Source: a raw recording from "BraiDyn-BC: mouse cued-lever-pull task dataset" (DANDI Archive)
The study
The collection pairs wide-field calcium imaging of mouse dorsal cortex with behavioural measurements over 15 sessions in which water-restricted, head-fixed mice learn to pull a lever with the right forelimb after a tone for water. The same mice were also imaged at rest.

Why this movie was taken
It is one of many routine recordings, not chosen for its content, and may be uneventful. It shows awake rest after training day 1, with the animal satiated: no tones or rewards, lever free to pull. Female VG1-GC#130 (VGluT1-Cre::Ai162, 193 days old) expresses GCaMP6s in excitatory neurons, imaged through the intact skull; signals are population activity, not single cells. Left panel: blue-excited fluorescence, fixed contrast. Right panel: blue minus violet dF/F, brighter = more active, against each pixel's 25th percentile in the clip, -6.3% (black) to +40.9% (white); some blood-flow signal remains on vessels. Olfactory bulbs at top, visual cortex at bottom, left hemisphere on the left. Nine raw frames are averaged per frame, about 0.3 s apart, 0-59.4 s, an excerpt of a longer recording; scale not recorded. Lever pulls: 41.7-42.0, 42.9-43.2, 53.1, 54.9 s; licks: 41.4-42.0 s. Load-sensor movement (1 = session average) is mostly 0.1-0.4, with 2 s means of 1.6 at 42-44 s and 0.9 at 54-56 s.

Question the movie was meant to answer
How does activity across the dorsal cortex vary over time and place at rest, and how, if at all, does it relate to the animal's movements?

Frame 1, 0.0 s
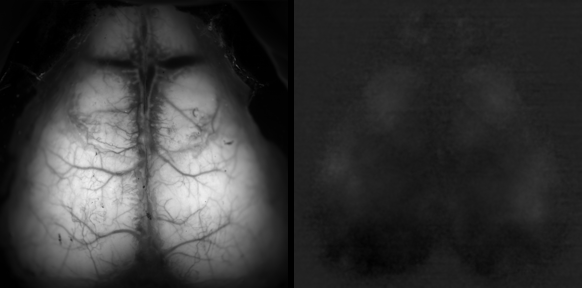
The dorsal cortex of an awake, resting mouse is seen here through the skull: motor areas behind the olfactory bulbs, somatosensory areas further back and to the sides, retrosplenial cortex along the midline and visual cortex at the rear. Its VGluT1-expressing excitatory neurons carry GCaMP6s, which brightens when spiking and synaptic input raise intracellular calcium. Each pixel pools many cell bodies and much neuropil, and the indicator's slow decay smears brief bursts over roughly a second. Callosal fibres link matching areas of the two hemispheres, while thalamic input and brainstem and basal forebrain neuromodulators set overall excitability, so resting cortex normally shows shifting, largely bilateral patterns. With no tones or rewards, the recording asks how much of that variation is internally generated and how much accompanies spontaneous movement.

At this moment the cortex is quiet, with most of it near its own low-activity baseline. Excitatory populations in frontal motor cortex are slightly raised on both sides, as are lateral, probably somatosensory, patches, while visual cortex sits just below baseline. The rough mirror symmetry favours weak coordinated activity over noise, though residual blood-flow signal could contribute. No pull or lick is logged now, so this faint pattern needs no lever action.

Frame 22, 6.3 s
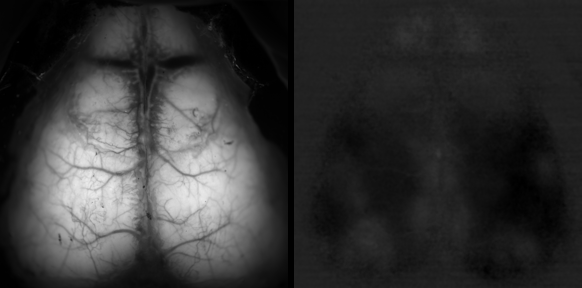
The resting cortex switches within seconds between a posterior-midline network and an anterolateral one, and is now back in a quiet state. Excitatory populations in retrosplenial cortex rose first, around 0.9-1.2 s, and by 2.1 s visual cortex and the whole midline strip were active while the somatosensory areas between stayed low. Frontal motor cortex and its lateral, probably orofacial, flank joined from 2.4 s, before the posterior activity had faded, and dominated by 3.3 s at about 13% dF/F. This anterior pattern weakened to near baseline, then jumped at 5.1 s to about 18%, reaching into somatosensory cortex. The olfactory bulbs were already rising before that second burst, so mitral and tufted cells, perhaps driven by sniffing, followed their own course.

Each pattern appeared in both hemispheres, as expected from callosal coupling and shared thalamic or neuromodulatory drive. No pull or lick was logged and load-sensor movement was low, so internal generation is likely, although whisking or facial movement was not measured. Lateral cortex has been below baseline since 6.0 s, perhaps from synchronous reduced firing or incompletely corrected blood flow.

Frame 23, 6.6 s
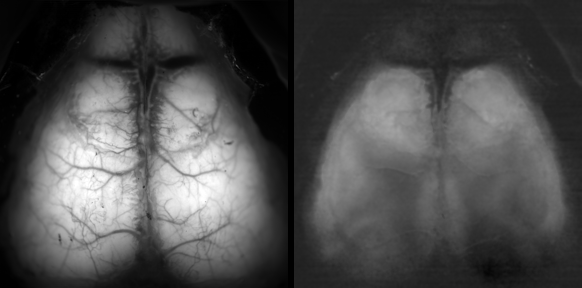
Excitatory populations across most of the dorsal cortex switch on together within one 0.3 s step, ending the quiet state. Frontal motor cortex and the lateral somatosensory margins of both hemispheres jump from at or below baseline to roughly 15-20% dF/F. Retrosplenial cortex rises less, the medial somatosensory-parietal areas between lag, and visual cortex joins only weakly on the left (5-8%), staying near or below baseline on the right.

Near-simultaneous recruitment of distant areas suggests a shared trigger, probably a thalamic or neuromodulatory volley spread by cortical and callosal connections; any travelling front would be too fast to resolve here. The rise is too abrupt for blood flow, which takes about a second or more, and the olfactory bulbs stay near baseline, arguing against an illumination change. Coming straight after the lateral dip, it favours synchronous silence followed by rebound, as in slow cortical fluctuations of quiet wakefulness. No pull or lick is logged, but the anterolateral emphasis leaves an unmeasured whisk or facial twitch possible.

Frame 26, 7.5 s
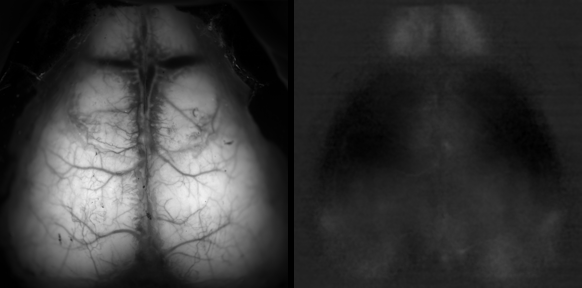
The anterolateral cortex falls silent again almost as abruptly as it switched on. Its excitatory populations hold the active state to 6.9 s, lose most of the signal by 7.2 s, and by 7.5 s lateral motor and somatosensory areas of both hemispheres are below baseline, roughly -5% dF/F. Raw fluorescence dims over frontal cortex too. The signal halves in about a quarter of a second, towards the fast end of GCaMP6s decay in mouse cortex (half-decay 0.36 s with wide spread in one transgenic line [PMC4177405]), so firing probably stopped nearly synchronously, through recruited inhibition, adaptation or withdrawn thalamic drive; incoming blood could now deepen the undershoot.

The dip-peak-dip sequence takes about 1.2 s, and this peak followed the 5.1 s activation by about 1.5 s, which strengthens the case for a slow cortical alternation over an isolated twitch. Midline areas fall less, and visual cortex, mostly left out of the peak, is now slightly above baseline.

The olfactory bulbs brighten as cortex darkens, which argues against an illumination change and suggests separate timing, perhaps from sniffing. No pull or lick is logged.

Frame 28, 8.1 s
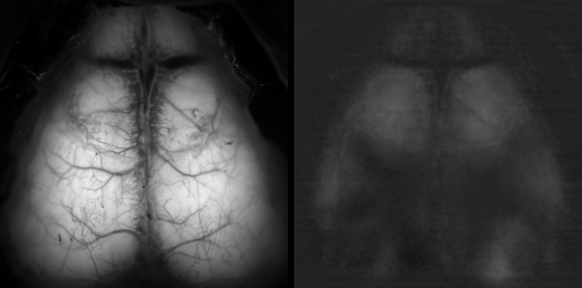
The frontal cortex starts another active phase after its quiet phase reaches its deepest point. At 7.8 s excitatory populations in lateral motor and anterior somatosensory areas of both hemispheres sink to the bottom of the display range, about -6% dF/F or lower. One step later frontal motor cortex rebounds to roughly 8%, with a weaker rise along the lateral somatosensory margins. The somatosensory-parietal areas between stay near or just below baseline, so this activation is weaker and more confined than the one at 6.6 s.

The return after about 1.5 s, again straight from a bilateral trough, strengthens the case for a recurring alternation, probably recovery from adaptation or inhibition plus renewed thalamic drive. A rhythmic facial movement remains possible; no pull or lick is logged.

Visual cortex follows its own course: a medial patch on the right stays active through both trough and rebound, with only a faint left counterpart. The olfactory bulbs fade as frontal cortex rises, again out of step with it.

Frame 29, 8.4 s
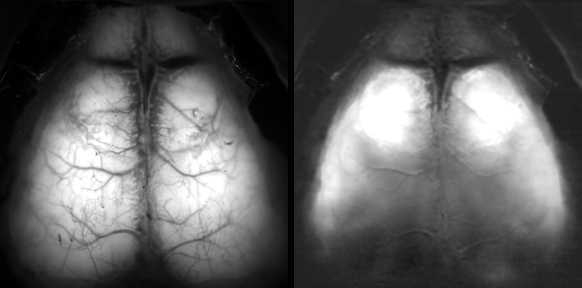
The frontal cortex goes from a weak rebound to the strongest activation so far within one 0.3 s step. Excitatory populations in frontal motor cortex of both hemispheres climb from about 7% to, in their core, beyond the 40.9% display limit, and the lateral, probably orofacial and whisker-related, somatosensory margins reach about 33%. Medial somatosensory-parietal cortex rises only to about 15%, while visual cortex stays near baseline and its right medial patch keeps its 4-6%. The 8.1 s activity is therefore better read as the start of this event than as a weaker cycle.

Such a steep bilateral rise suggests strongly synchronized firing, probably recurrent excitation amplified by thalamic or neuromodulatory drive. Raw fluorescence brightens by the same amount in the same areas, and the change is too fast for blood flow to explain. Brief, bilaterally symmetric flashes strongest in anterolateral cortex also occur as interictal-like events in some GCaMP6 mouse lines [PMC5604087], so an abnormal discharge remains possible.

A very small tissue shift accompanies the burst, and load-sensor movement over 8-10 s, though still low at 0.4, is the highest so far. An unmeasured facial or postural movement is therefore more plausible than before, though no pull or lick is logged.

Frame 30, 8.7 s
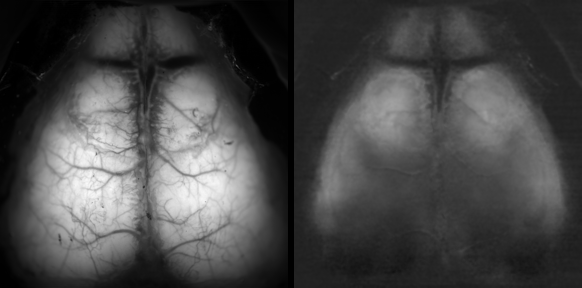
The frontal cortex ends its burst almost as fast as it began, so the strong synchronous firing lasted only a few tenths of a second. Excitatory populations in frontal motor cortex fall from around or beyond the 40.9% limit to roughly 17% in one step, and the lateral somatosensory margins drop to less than half their peak, with raw fluorescence dimming too. Both hemispheres keep the same anterolateral pattern, so activity fades in place with no visible spread backwards.

The signal halves in about 0.3 s, close to the faster GCaMP6s decays reported in mouse cortex [PMC4177405], so firing probably nearly stopped, through recruited inhibition, adaptation or withdrawn drive; the remaining signal may be mostly lingering calcium. The small tissue shift shrinks as well, so slight movement may have added to the apparent peak, and a brief unmeasured twitch remains possible.

Visual cortex slips to or just below baseline, still outside the event. The olfactory bulbs brighten to about 8% as cortex falls, repeating their out-of-step behaviour at 7.5 s. No pull or lick is logged.

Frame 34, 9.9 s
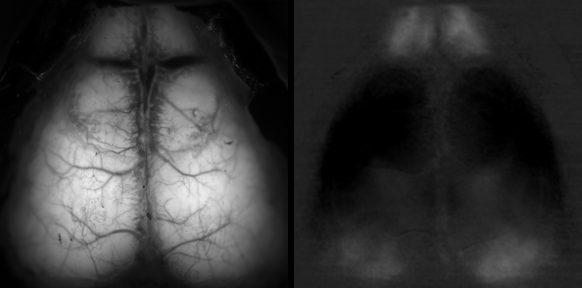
The cortex swings from an anterolateral burst to the opposite arrangement: frontal motor and lateral somatosensory areas go silent while posterior areas become active. Frontal excitatory populations reach near baseline by 9.0 s, drop below it by 9.3 s, and by 9.9 s much of the anterolateral cortex on both sides is at or near the -6.3% display limit. This trough is broader and lasts longer than the one at 7.8 s, as stronger adaptation or recruited inhibition after a larger burst might produce. Blood arriving about a second after the burst could deepen it, so its size need not all be lost firing.

Posterior activity builds over 9.3-9.6 s in parietal patches and visual cortex, both at about 5-8%. The parietal patches then fade, while visual cortex stays at about 4% on the left and 7% on the right. This may be an internal shift between networks, since no pull or lick is logged, although load-sensor movement, at 0.4 for 8-10 s, is slightly above the earlier resting values. The olfactory bulbs rise to a peak of about 12% near 9.6 s, again opposite to frontal cortex.

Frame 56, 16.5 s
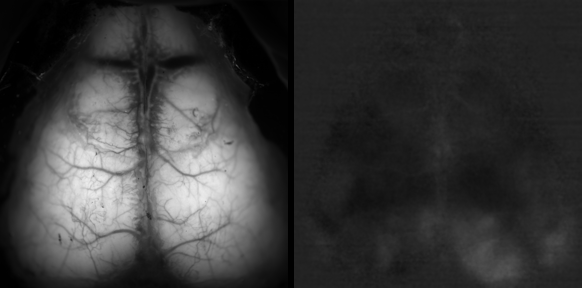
The excitatory populations of frontal cortex recover from the trough without another strong burst, and the largest fluctuations move to visual cortex. The anterolateral trough lasts to 10.5 s; frontal motor areas rebound to about 4% at 10.8 s and settle near baseline while the lateral margins stay low. Medial visual cortex then activates first and mainly on the left, at about 13% against 3% on the right at 12.3 s, and only becomes bilateral by 13.5 s. Frontal motor and lateral somatosensory areas join weakly at 13.2 s, so the earlier front-back opposition is not a fixed rule.

At 14.7 s a separate pattern appears for about 0.6 s: paired lateral somatosensory foci, about 13% on the left and 8% on the right, light up with medial frontal cortex. These are probably whisker barrel and whisker-motor areas, so whisking is a likely cause, though whisking was not recorded.

Visual cortex falls below baseline on both sides by 15.3 s, and by 16.5 s a right medial patch has recovered to about 7%, with nothing on the left. The dominant side has thus reversed, so each hemisphere's visual circuits can act partly alone. Adaptation, inhibition or delayed blood flow may deepen the posterior trough. The olfactory bulbs dip as visual cortex rises. No pull or lick is logged.

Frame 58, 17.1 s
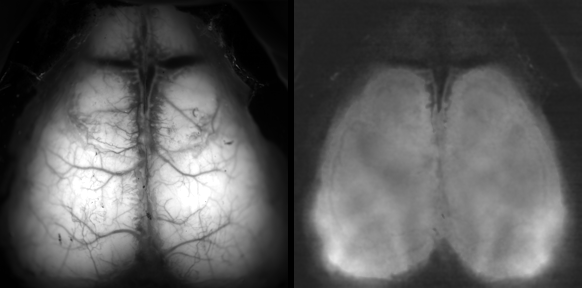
The whole dorsal cortex activates together for the first time, in an event led by posterolateral rather than frontal areas. By 16.8 s excitatory populations in both hemispheres have left baseline, reaching about 20% dF/F at the posterolateral margins but only 5-10% in frontal cortex. By 17.1 s those margins, probably lateral visual and adjoining auditory-temporal cortex, exceed 30%, while most other areas, including the previously quiet medial somatosensory-parietal cortex, reach roughly 12-18%. Anterior somatosensory patches lag slightly, most clearly on the left.

The near-simultaneous bilateral onset suggests a shared thalamic or neuromodulatory drive, with the posterolateral areas most strongly recruited; an unrecorded sound or a brief arousal could do this, as could an internal cortical event. The rise is too fast for blood flow, raw cortical fluorescence brightens too, and the olfactory bulbs stay near baseline, arguing against an illumination change. No pull or lick is logged, so lever action is not needed. The right medial visual activity at 16.5 s did not become the focus, so it is unlikely to have seeded this event.

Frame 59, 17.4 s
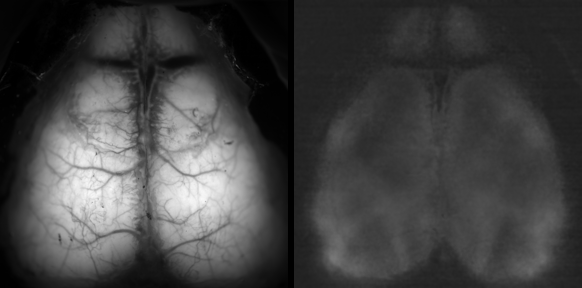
The whole-cortex event collapses as quickly as it arose. Excitatory populations lose more than half their signal in one step: the posterolateral margins fall from about 30% to roughly 11% dF/F, most other areas to about 4-6%, and frontal cortex nearly to baseline. Activity fades in place on both sides, leaving the strongest remnants at the posterolateral and anterior lateral margins and weaker ones beside medial visual cortex, with no visible spread. Firing probably stopped nearly everywhere at once, through recruited inhibition or loss of a shared drive.

The signal halves in about 0.2-0.3 s, a fast but possible decay for GCaMP6s (half-decay 0.36 s with wide spread in one transgenic line [PMC4177405]), and uncorrected fluorescence falls just as steeply, so blood-flow correction is not the cause. Brief interictal-like events are known in some GCaMP6 lines, occasionally even with the VGluT1-Cre driver, but they usually favour anterolateral cortex and spare visual cortex [PMC5604087], so this posterior-led event fits them less well.

The olfactory bulbs brighten to about 4% as cortex falls, again out of step. No pull or lick is logged.

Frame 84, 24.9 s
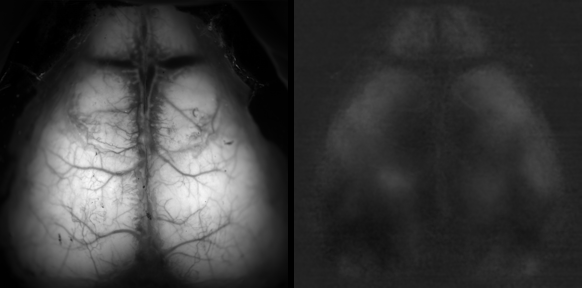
The resting cortex comes out of the whole-cortex event through a silence that sweeps from front to back, then passes through a series of weaker regional patterns. Frontal and somatosensory populations drop first, to about -5% by 18.0 s, while visual cortex is still near baseline. By 18.6 s visual and parietal cortex are lowest, at about -4 to -6%, just as lateral frontal motor cortex becomes active on both sides. Adaptation or inhibition fits this; uncorrected fluorescence is dimmer still over the posterolateral margins, so a blood-flow response also follows there. The trough lasts in left visual cortex at 19.8 s.

Retrosplenial and lateral somatosensory populations are active at 19.8 s. By 21.0 s activity is mainly somatosensory, with a stronger visual patch on the right, and retrosplenial cortex is below baseline from 21.3 s. Lateral somatosensory cortex peaks at about 10% at 23.1 s. After a lull around 23.7 s, frontal motor and lateral areas return to about 7%, with a parietal focus mainly on the left.

The olfactory bulbs brighten strongly with somatosensory cortex, peaking near 15% at 21.6 s, so their out-of-step behaviour is not a rule. Coupled sniffing and whisking could link them, but neither was measured; no pull or lick is logged.

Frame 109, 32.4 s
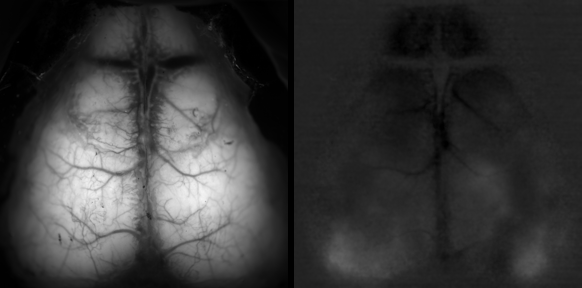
The resting cortex produces another sharp frontal burst, then moves through a somatosensory pattern into slower visual activity. At 25.2 s excitatory populations in frontal motor cortex of both hemispheres jump from about 7% to 20% dF/F in one step, with lateral somatosensory margins at 10-15%. The burst halves in about 0.35 s, consistent with GCaMP6s decay, and leaves no deep frontal trough, so a post-burst silence is not obligatory. At 26.1 s paired somatosensory, parietal and lateral visual patches are active, the parietal focus now with a clear right partner. By 26.7-27.3 s activity fills posterolateral somatosensory and visual cortex while frontal motor cortex stays low, and the olfactory bulbs then brighten. This fades by 28.8 s, leaving weak retrosplenial activity.

Visual populations activate from 29.7 s, peak at about 17-22% laterally at 30.9 s, and decline to about 8-10% by 31.5-32.4 s, broader on the left throughout. The course suggests repeated drive, perhaps from arousal or visual input, followed by a weaker tail.

From about 29.4 s midline vessels and surface veins darken, and in visual cortex about half of the late signal is added by the blood-flow correction. The olfactory bulbs fall toward the display floor over the same period, which need not mean neuronal silence. No pull or lick is logged.

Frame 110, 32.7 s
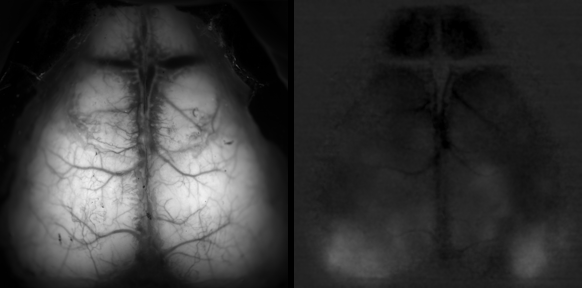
The visual cortex keeps its activity while neighbouring areas lose a little signal, so this is mainly a continuation of the slow posterior pattern. Excitatory populations in lateral visual cortex stay raised at roughly 9-10% dF/F on both sides, still broader on the left. The right parietal patch fades slightly, and lateral somatosensory cortex in both hemispheres slips just below baseline. Unlike the bursts at 6.6, 8.4 and 17.1 s, which rose or collapsed within one step, this visual activity holds across consecutive frames, which suggests sustained weak drive, although lingering calcium adds to it. Its size is uncertain: uncorrected fluorescence is only about 6% above baseline there, and the rest comes from the blood-flow correction.

The small bilateral somatosensory dip could be reduced firing or blood flow. The midline vessels remain dark and the olfactory bulbs sink further toward the display floor, so vascular signal is still present and the dip is weak evidence for inhibition. No pull or lick is logged.

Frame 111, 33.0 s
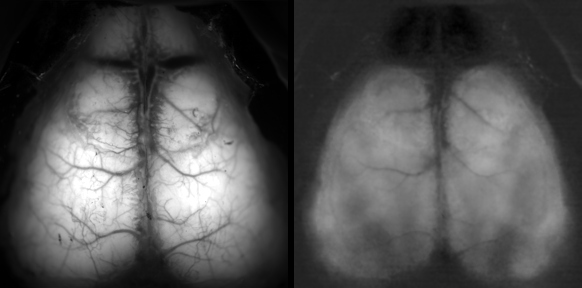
The whole dorsal cortex activates together for a second time, and more evenly than at 17.1 s. Within one 0.3 s step, excitatory populations in frontal motor, somatosensory, parietal and retrosplenial-side cortex of both hemispheres jump from near or just below baseline to roughly 14-19% dF/F. The posterolateral margins are again among the strongest, but the right frontal and medial somatosensory areas nearly match them. Parts of visual cortex just medial to those margins rise least, to about 7%. The preceding visual activity therefore did not simply spread forward, although prior activity may have left some visual circuits less recruitable.

Simultaneous recruitment this wide points to a shared thalamic or neuromodulatory volley amplified by corticocortical connections; an interictal-like discharge remains possible. Raw cortical fluorescence brightens while the olfactory bulbs stay near the display floor, arguing against an illumination change, and the rise is too fast for blood flow. Faint skull-margin edges leave a small movement possible, but no pull or lick is logged.

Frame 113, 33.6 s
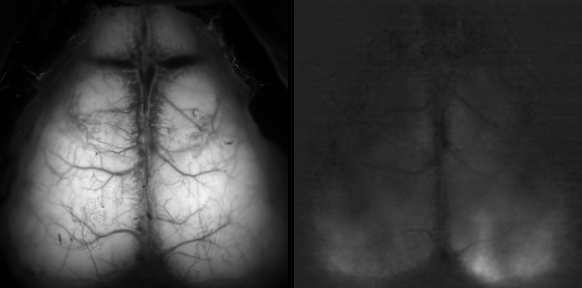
The whole-cortex event ends in about 0.6 s everywhere except visual cortex, which stays active as a separate focus. Excitatory populations in frontal motor and somatosensory areas of both hemispheres fall together from roughly 14-19% dF/F to about 11% at 33.3 s, then to near baseline, with slightly more left beside the midline. Raw fluorescence dims too. The uniform fall suggests a shared drive was lost or widespread inhibition was recruited; its second step is near the fast limit for GCaMP6s, so firing probably stopped almost completely.

The right medial visual patch brightens by 33.3 s, while the rest is already fading, and reaches about 17%, with more than 20% at its core; lateral visual cortex stays near 10% on both sides, and left medial visual cortex is weaker at 5%. This is roughly where the right-sided activity at 8.1 and 16.5 s appeared, although just before this event visual activity was broader on the left. A locally excitable circuit or one-sided thalamic input could explain it.

The olfactory bulbs recover from near the display floor to baseline within the same 0.6 s, so their darkness was probably not purely slow blood flow. No pull or lick is logged.

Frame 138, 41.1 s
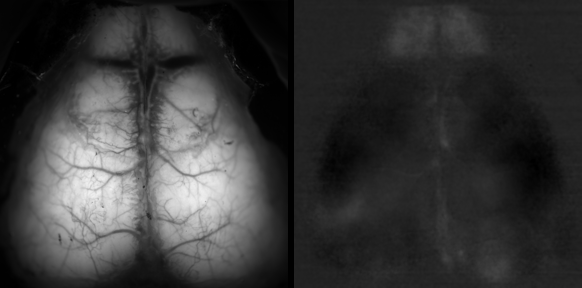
The resting cortex passes through a series of large regional events from back to front, then falls quiet just before the first logged movements. After the whole-cortex event, frontal and somatosensory areas sink to the display floor by 34.2 s, while medial visual cortex stays active mainly on the right, at about 21% against 5-8% on the left, and keeps that bias to 36.0 s. At 36.6-36.9 s the visual activity becomes bilateral and broadens over the cortex, reaching about 20-26% in visual, 19% in posterolateral and 15% in parietal areas but only about 6% in frontal areas; the olfactory bulbs join and the visual part fades over a second or more. Excitatory populations in anterolateral frontal cortex then fire a sharp burst, from below baseline at 38.4 s to about 15% at 38.7 s and 32% at 39.0 s, gone by 39.6 s. At 39.9 s medial frontal, retrosplenial and lateral somatosensory areas activate together at 8-14%.

Successive recruitment of distinct networks suggests shifting corticocortical and thalamic drive; the separate peaks with quiet gaps argue against one travelling wave.

By 41.1 s the lateral frontal and somatosensory cortex of both hemispheres is about 4% below baseline. Licking begins 0.3 s later and the lever pull 0.6 s later, so this trough could precede movement, but deeper troughs occurred without any. Midline vessels now appear bright instead of dark, so blood flow may contribute.

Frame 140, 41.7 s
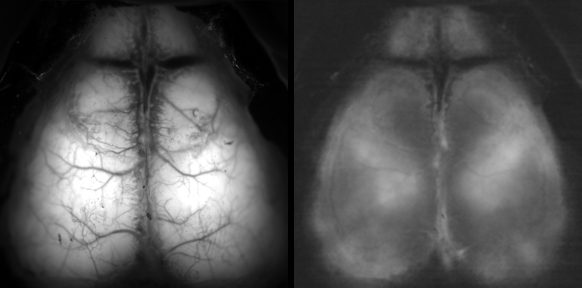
The dorsal cortex activates around the first logged movements, with limb and body somatosensory areas leading rather than frontal motor cortex. As licking begins at 41.4 s, excitatory populations rise from the trough in both hemispheres, reaching about 14% dF/F in paired somatosensory patches. By 41.7 s, as the lever pull begins, those patches reach roughly 25%, probably covering forelimb and more medial hindlimb or trunk areas. Lateral and visual cortex join, while medial frontal cortex rises least, to about 8%. Raw fluorescence brightens over the same patches.

The rise precedes the logged pull, so lever displacement alone cannot have started it. Postural or limb movement before the pull, motor-related input and arousal could all contribute. A right-forelimb pull should favour left cortex, so the near-symmetry suggests whole-body movement or shared neuromodulatory drive. Unlike the 8.4 s burst, activity builds over two steps in a different pattern, fitting sustained drive. Bright midline vessels indicate some movement or blood-flow signal too.

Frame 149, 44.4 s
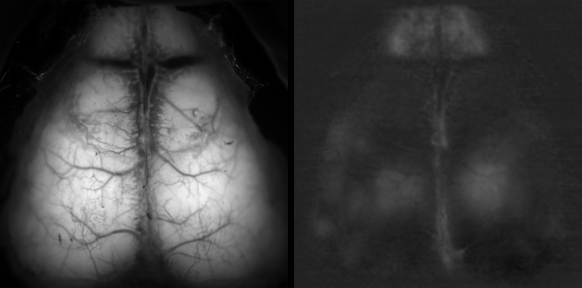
The limb and body somatosensory cortex stays active through this movement bout, while frontal motor cortex drops out early. Excitatory populations in the paired medial patches, probably hindlimb or trunk areas, peak around 42.6 s at roughly 30% dF/F, then outlast the more anterolateral, probably forelimb, extension, which peaks at 42.0-42.3 s. Frontal cortex is already fading at 42.6 s and lies near baseline at 43.5-43.8 s, with only a brief rise to about 4% at 44.1 s, even though a second pull occurs at 42.9-43.2 s.

Load-sensor movement is highest at 42-44 s, so sustained sensory feedback from whole-body or postural movement fits better than a lever command. The patches are slightly stronger on the right, against what a right-forelimb pull alone predicts. Their fade over more than a second, to about 7% by 44.4 s, is slower than the abrupt earlier collapses, so firing probably wound down gradually.

The olfactory bulbs brighten strongly by 42.6-43.2 s and outlast most cortical activity, perhaps through sniffing or arousal, though blood flow or movement may contribute.

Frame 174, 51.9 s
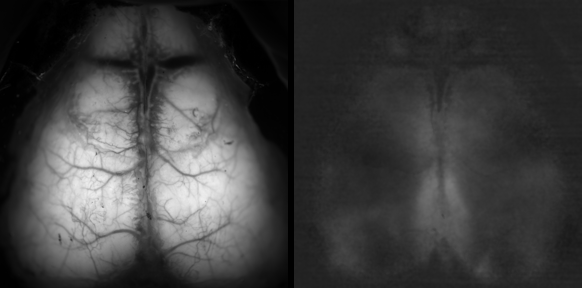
The limb and body somatosensory cortex twice repeats its movement-bout pattern without a logged pull or lick, then gives way to a midline network. After the bout, activity is weak around the midline at 45.6 s, but by 45.9-46.2 s the paired medial patches return to about 10-12% dF/F with lateral somatosensory cortex and, soon after, the olfactory bulbs. This fades and the cortex is nearly quiet by 47.4-48.0 s, apart from a weak frontal rise to about 6% at 48.3 s. Midline vessels go from bright to dark by 46.8 s, probably a passing blood-flow response.

Lateral somatosensory and visual populations rise on both sides at 49.5 s. By 50.7 s the paired patches reach about 21% on the right and 13% on the left, with frontal cortex low and the olfactory bulbs bright. Load-sensor movement for 50-52 s is 0.4, the top of the resting range, so either a small unlogged limb or postural movement drove them, or this network also activates internally; the pattern alone is therefore not a reliable sign of lever use.

By 51.9 s those patches are near baseline and retrosplenial cortex reaches about 12%, with medial frontal activity of about 8%. The next pull is 1.2 s away, but retrosplenial activity has occurred before without one.

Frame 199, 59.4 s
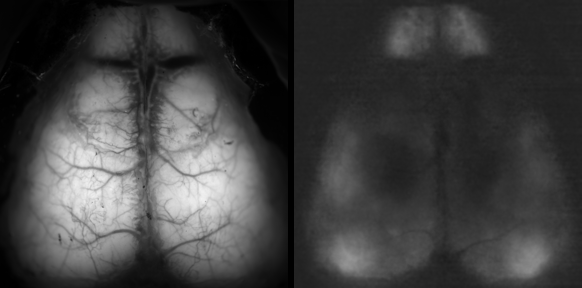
The cortex responds differently around the last two pulls, then ends in a posterior-lateral pattern. At the 53.1 s pull, excitatory populations in frontal motor cortex and along the lateral margins are active on both sides at roughly 8-12% dF/F, after a weaker frontal rise at 52.8 s, while visual cortex and the olfactory bulbs are low. By 54.6 s the lateral and visual areas are about 4-6% below baseline. The medial somatosensory-parietal patches then begin to rise at the 54.9 s pull and peak 0.3-0.6 s later at about 12-15%, with the adjoining forelimb area stronger on the right; they are fading by 56.1 s.

The somatosensory pattern falls in the window of raised load-sensor movement (54-56 s), supporting feedback from body movement, although it also appeared at 50.7 s without a logged pull. Pulls therefore have no single cortical signature in these few examples.

After a brief frontal-lateral rise at 56.4 s and a weak, right-biased visual phase at 57.0-57.6 s, lateral visual cortex activates on both sides by 58.2 s and reaches about 20% at 59.1 s, joined by lateral, probably whisker, somatosensory cortex, mainly on the left, and the bulbs. With no pull logged then, arousal, whisking with sniffing, or internal drive could explain it.

